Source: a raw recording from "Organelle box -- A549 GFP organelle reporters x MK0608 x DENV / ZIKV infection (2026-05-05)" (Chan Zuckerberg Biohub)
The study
Live A549 human lung adenocarcinoma cells carrying one GFP organelle marker and one mCherry virus reporter are imaged with or without dengue or Zika virus, in MK-0608 (an inhibitor of viral genome replication) or its solvent DMSO.

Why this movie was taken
It is one field of 16 from well G3, uninfected with 30 µM MK-0608, a drug-without-virus control to set beside uninfected DMSO (G2) and Zika-infected DMSO (G4) wells. Top left: GFP-G3BP1, a stress granule marker (maximum projection, which may miss part of the cells' depth). Top right: label-free phase, one plane. Bottom left: mCherry pAL17, a ZIKV translocation sensor; from general knowledge, such sensors are anchored in the endoplasmic reticulum and move into the nucleus once cut by the viral protease. Bottom right: merge, GFP green, mCherry magenta. Spinning-disk confocal, 0.353 µm per pixel. Only four frames, 0, 6, 12 and 18 h after the first, so cells can move, divide or detach unseen. Fluorescence is shown at gamma 0.7 with fixed contrast and can saturate; bleaching, drift and focus are uncorrected. The field was not chosen for its content and may be uneventful.

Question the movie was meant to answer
In uninfected cells given MK-0608, do the distributions of G3BP1 and the sensor, or the number and shape of the cells, change over 18 h?

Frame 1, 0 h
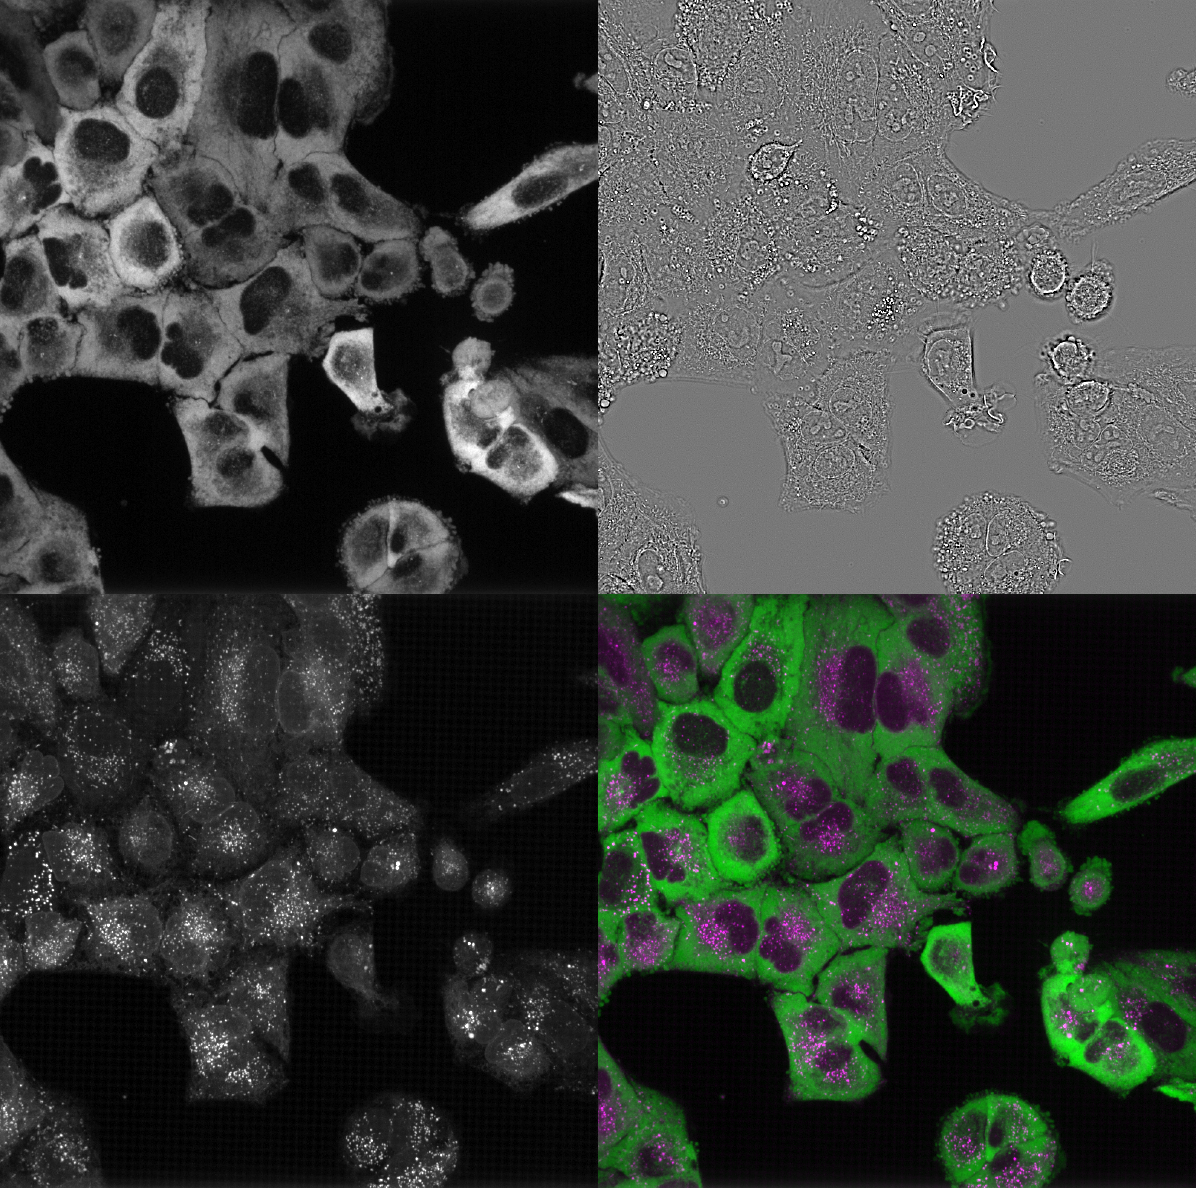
These A549 cells, a line derived from human lung adenocarcinoma, form a cohesive epithelial sheet with ragged free edges, a separate island and a few loosely attached cells. G3BP1 is an RNA-binding protein that normally stays dispersed in the cytosol. When translation initiation stalls and untranslated mRNA accumulates, it condenses with that RNA into stress granules. The sensor should stay tethered to the endoplasmic reticulum unless Zika protease frees it to enter the nucleus. MK-0608 is a nucleoside analogue aimed at the viral polymerase, so without virus this well asks whether the drug alone stresses the cells, slows their growth or shifts either reporter.

At the start, the cells look largely unstressed. G3BP1 fills the cytoplasm and is largely excluded from nuclei, with only faint specks and no obvious large granules; its level differs between neighbours, probably reflecting reporter expression. The sensor shows a dim cellular haze and many bright cytoplasmic puncta, often clustered beside the nucleus. Nuclei are not bright, which argues against widespread cleavage. The puncta may be mCherry collecting in lysosomes or aggregates, but no marker here tests that. Several nuclei are deeply lobed, and a few small, rounded cells at the margins could be dividing, poorly attached or dying; one frame cannot tell.

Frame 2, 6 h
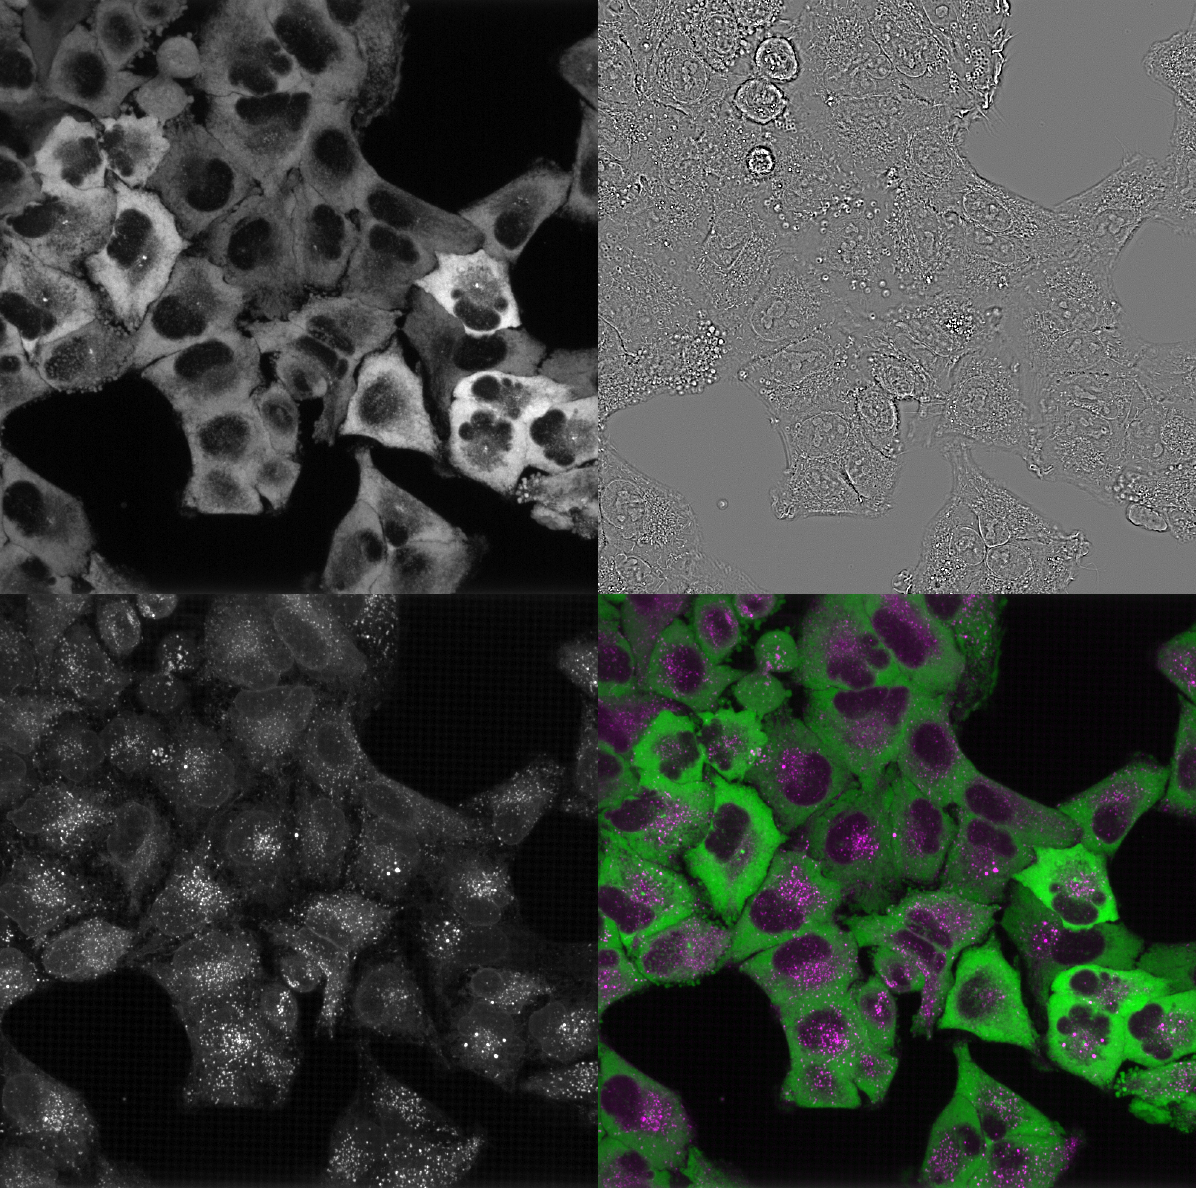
The A549 cells are spreading and migrating, closing gaps between groups; they now cover about 74% of the field, up from 64%. The main sheet now meets the cells to its right, and the compact three-cell island has flattened and drawn out a pointed protrusion. Actin-driven edges and new cell-cell contacts probably power this, though neither is labelled. Proliferation has probably begun: in the upper left, a strongly G3BP1-expressing cell with one oval nucleus has given way to two adjoining cells of similar G3BP1 level. Both members of the pair have deeply lobed nuclei, so lobing may arise as nuclei reform after an imperfect mitosis, although lobed neighbours could instead have moved in. The small rounded cells at the right margin are no longer recognisable; they may have spread, moved or detached. Two other rounded cells now touch in the upper sheet, with equal, nearly uniform G3BP1. That could fit mitosis, when the nuclear envelope opens, but also detachment or death. A smaller refractile body near them, at the place of one seen at 0 h, has little G3BP1 and is probably dead or detaching.

G3BP1 stays mostly diffuse and outside nuclei. A few cells contain one or two specks, often beside a lobed nucleus and brighter than at 0 h, far short of a widespread stress-granule response. The sensor remains in cytoplasmic puncta and haze, with faint nuclear rims consistent with endoplasmic reticulum tethering and no general nuclear filling. Multilobed nuclei were already present at the start, so they cannot be ascribed to the drug from this field.

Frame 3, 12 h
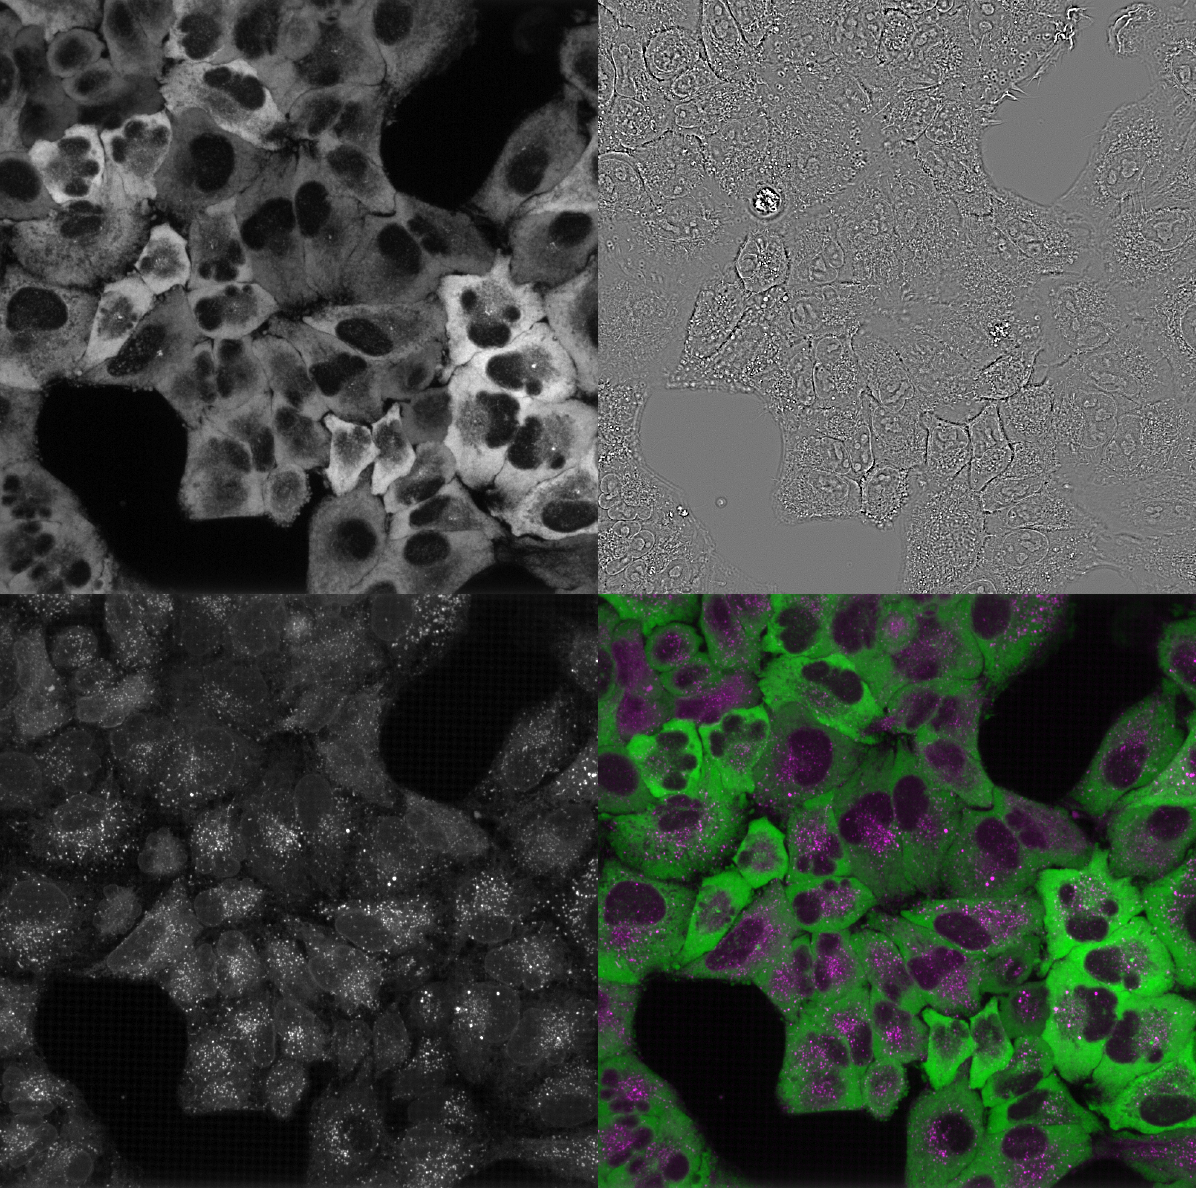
The uninfected A549 cells are still growing into a more continuous sheet, now covering about 86% of the field, and proliferation under MK-0608 gains further support. Near the former lower gap, one strongly G3BP1-expressing cell with a single rounded nucleus has given way to two smaller adjacent cells of similar brightness. A second bright cell, on the left of the sheet, has likewise been replaced by a pair, and in the upper left two small cells lie where one dimmer cell was. Division is the likeliest explanation, because daughters would share the parent's reporter level, though six-hour sampling leaves migration possible. The two touching rounded cells of 6 h are gone; spread cells occupy that place, which would fit flattening after mitosis but does not exclude detachment. The lower island has joined the sheet, probably through both new cells and spreading. The small refractile body present at 6 h is still on the sheet, without comparably bright G3BP1, which fits a dead or detaching cell better than a mitotic one.

G3BP1 remains diffuse with isolated specks, so no widespread stress-granule response has emerged. Its haze over nuclei in the small paired cells may be cytoplasm projected above and below them. The sensor still forms cytoplasmic puncta, fewer of them bright than at 0 h, without general nuclear filling. Multilobed nuclei persist, their cause unresolved.

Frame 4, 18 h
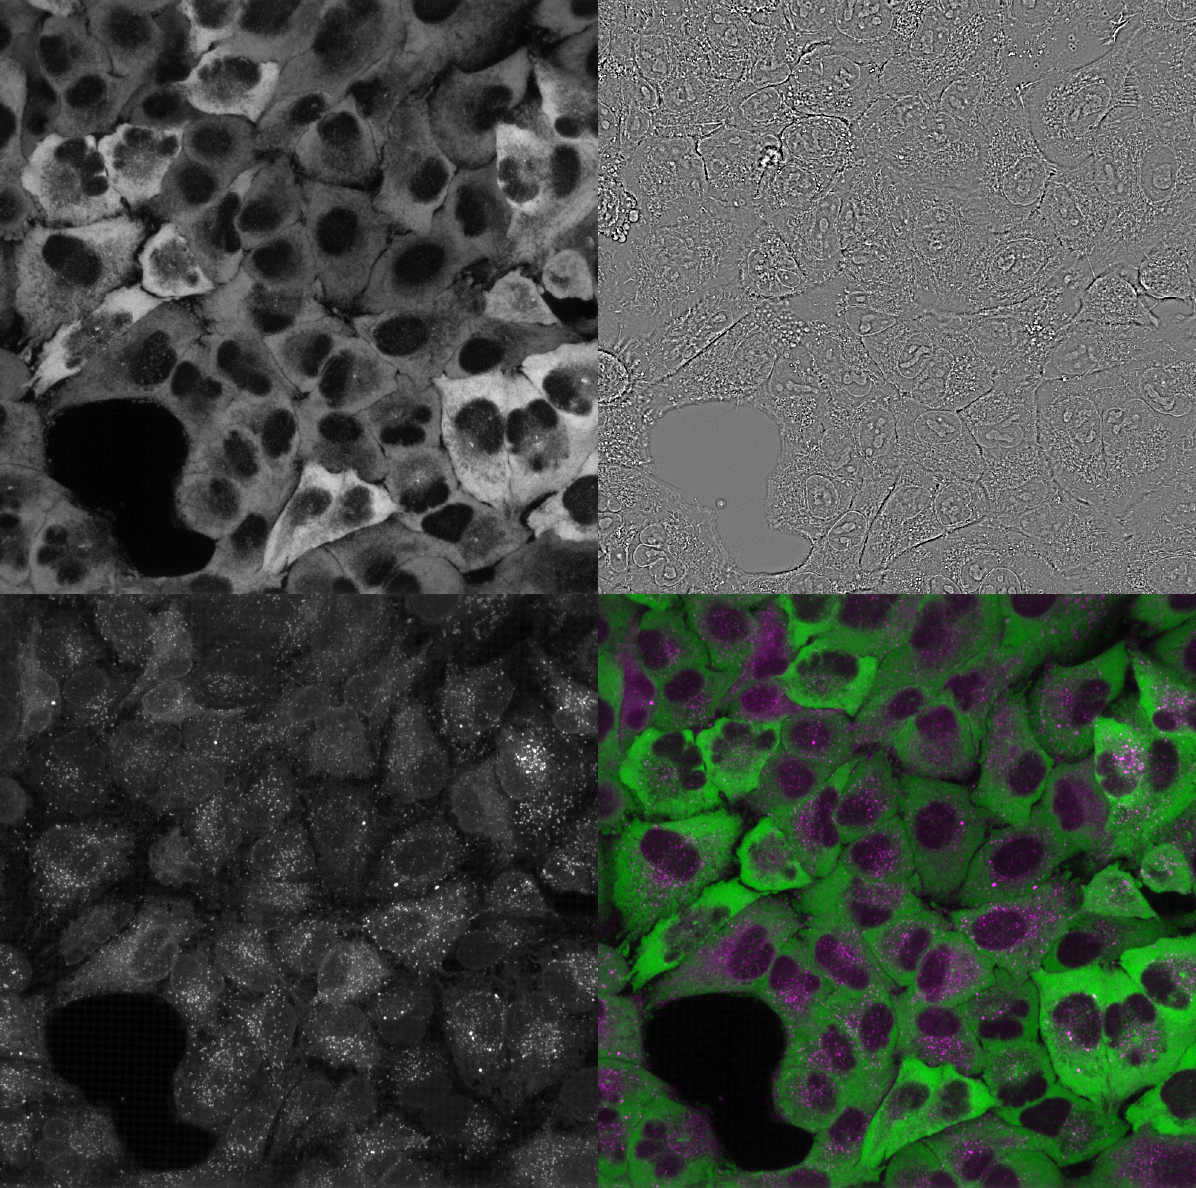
The uninfected A549 sheet is approaching confluence at about 95% cover: spreading, migration and probably proliferation have filled the upper-right gap and narrowed the lower one to a smooth-edged hole. The field holds roughly 63 cells against 40 at 0 h, so cell number has risen about as much as covered area and each cell still occupies a similar area. A dim cell with one large nucleus in the upper left has been replaced by two neighbours with smaller nuclei and matching G3BP1 levels, another likely division. The bright pair near the former lower gap has flattened, and its two nuclei now lie in nearly continuous G3BP1 signal. They may be tightly apposed daughters, or cytokinesis may have failed; without a membrane marker this is unresolved. The refractile body persists, smaller and irregular, which favours a dead cell.

G3BP1 remains diffuse and mostly extranuclear, with isolated specks. Bright sensor puncta have thinned steadily, from about 130 at 0 h to about 40, while the diffuse sensor haze has held level. Vehicle-treated fields also lose bright puncta, so the drug need not be the cause. One multilobed cell at the right is an exception, with unusually large, clustered puncta, perhaps lysosomal. Nuclei are not filling: the sensor's nuclear level stays slightly below the level around the nucleus. Over these four frames, MK-0608 neither prevents sheet expansion nor visibly induces widespread stress granules or sensor translocation; subtler effects need more fields and wells.

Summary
A549 cells migrate, spread and divide to cover open surface. Their G3BP1 stays dispersed in the cytosol unless stalled translation drives it into stress granules, and the sensor should stay on the endoplasmic reticulum unless viral protease cuts it. At 0 h the cells formed a ragged sheet with a separate island, diffuse extranuclear G3BP1, and sensor in cytoplasmic haze and puncta. By 6 h the sheet had met cells to its right, the island had flattened and put out a protrusion, and one bright cell in the upper left had probably divided; a few rounded cells could have been mitotic, detaching or dying. By 12 h the island had joined the sheet, and two more single bright cells had been replaced by pairs of similar G3BP1 level, probably by division. By 18 h another likely division had occurred, the upper-right gap was filled, and one narrowed hole remained below. A small refractile, probably dead body lay on the sheet from 6 h, and probably from 0 h. Neither reporter redistributed widely.

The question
Largely answered for this field. G3BP1 stayed diffuse and mostly extranuclear, with isolated specks but no widespread granules. The sensor's nuclear level stayed slightly below its perinuclear level (median ratio 0.85 at 0 h, 0.93 at 18 h). A Zika-infected DMSO field measured the same way rose from 1.0 to 1.7 and gained many bright G3BP1 granules, so a response of that size would have been detected. Bright sensor puncta fell from about 130 to 40 while the diffuse haze held level, which simple uniform bleaching explains poorly; focus, dilution by growth or turnover remain possible. Two uninfected DMSO fields also lost bright puncta, so the drug need not be responsible. Cells rose from about 40 to 63, through probable division and immigration, and cover rose from 64% to 95%, so area per cell changed little as ragged groups became a near-confluent sheet. The two DMSO fields went from about 61–63% to 83–97% cover, so no gross growth defect is apparent. Lobed nuclei were present throughout, and in DMSO. Granules lasting less than six hours could be missed, and subtle drug effects need more fields and replicate wells.

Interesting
1. Many cells had deeply lobed or possibly multiple nuclei from 0 h. One cell with an oval nucleus was apparently replaced by two lobed daughters by 6 h, and one bright pair at 12 h appeared by 18 h as two nuclei in nearly continuous G3BP1 signal. Failed cytokinesis or faulty chromosome segregation could contribute. Lobing is also common in the DMSO fields, so MK-0608 is not required; its cause is not known. DNA and membrane dyes with imaging every few minutes, with and without drug, would test this.

2. Sensor puncta were abundant without virus, with or without drug, and one multilobed cell at 18 h held unusually large clusters while puncta elsewhere faded. The reporter may be entering lysosomes, where mCherry stays fluorescent [PMC3931630], or aggregating. The puncta are certain; their identity is a guess. LysoTracker or LAMP1, plus autophagy inhibition, would distinguish these.

3. Single G3BP1 specks, often beside a lobed nucleus, were faint at 0 h, brightest at 6 and 12 h, and weaker by 18 h. Similar specks occur in DMSO fields. They could be small stress granules or reporter aggregates. Confidence is low. Staining for TIA1, poly(A) RNA and a centrosome marker, and testing whether cycloheximide dissolves them, would help.

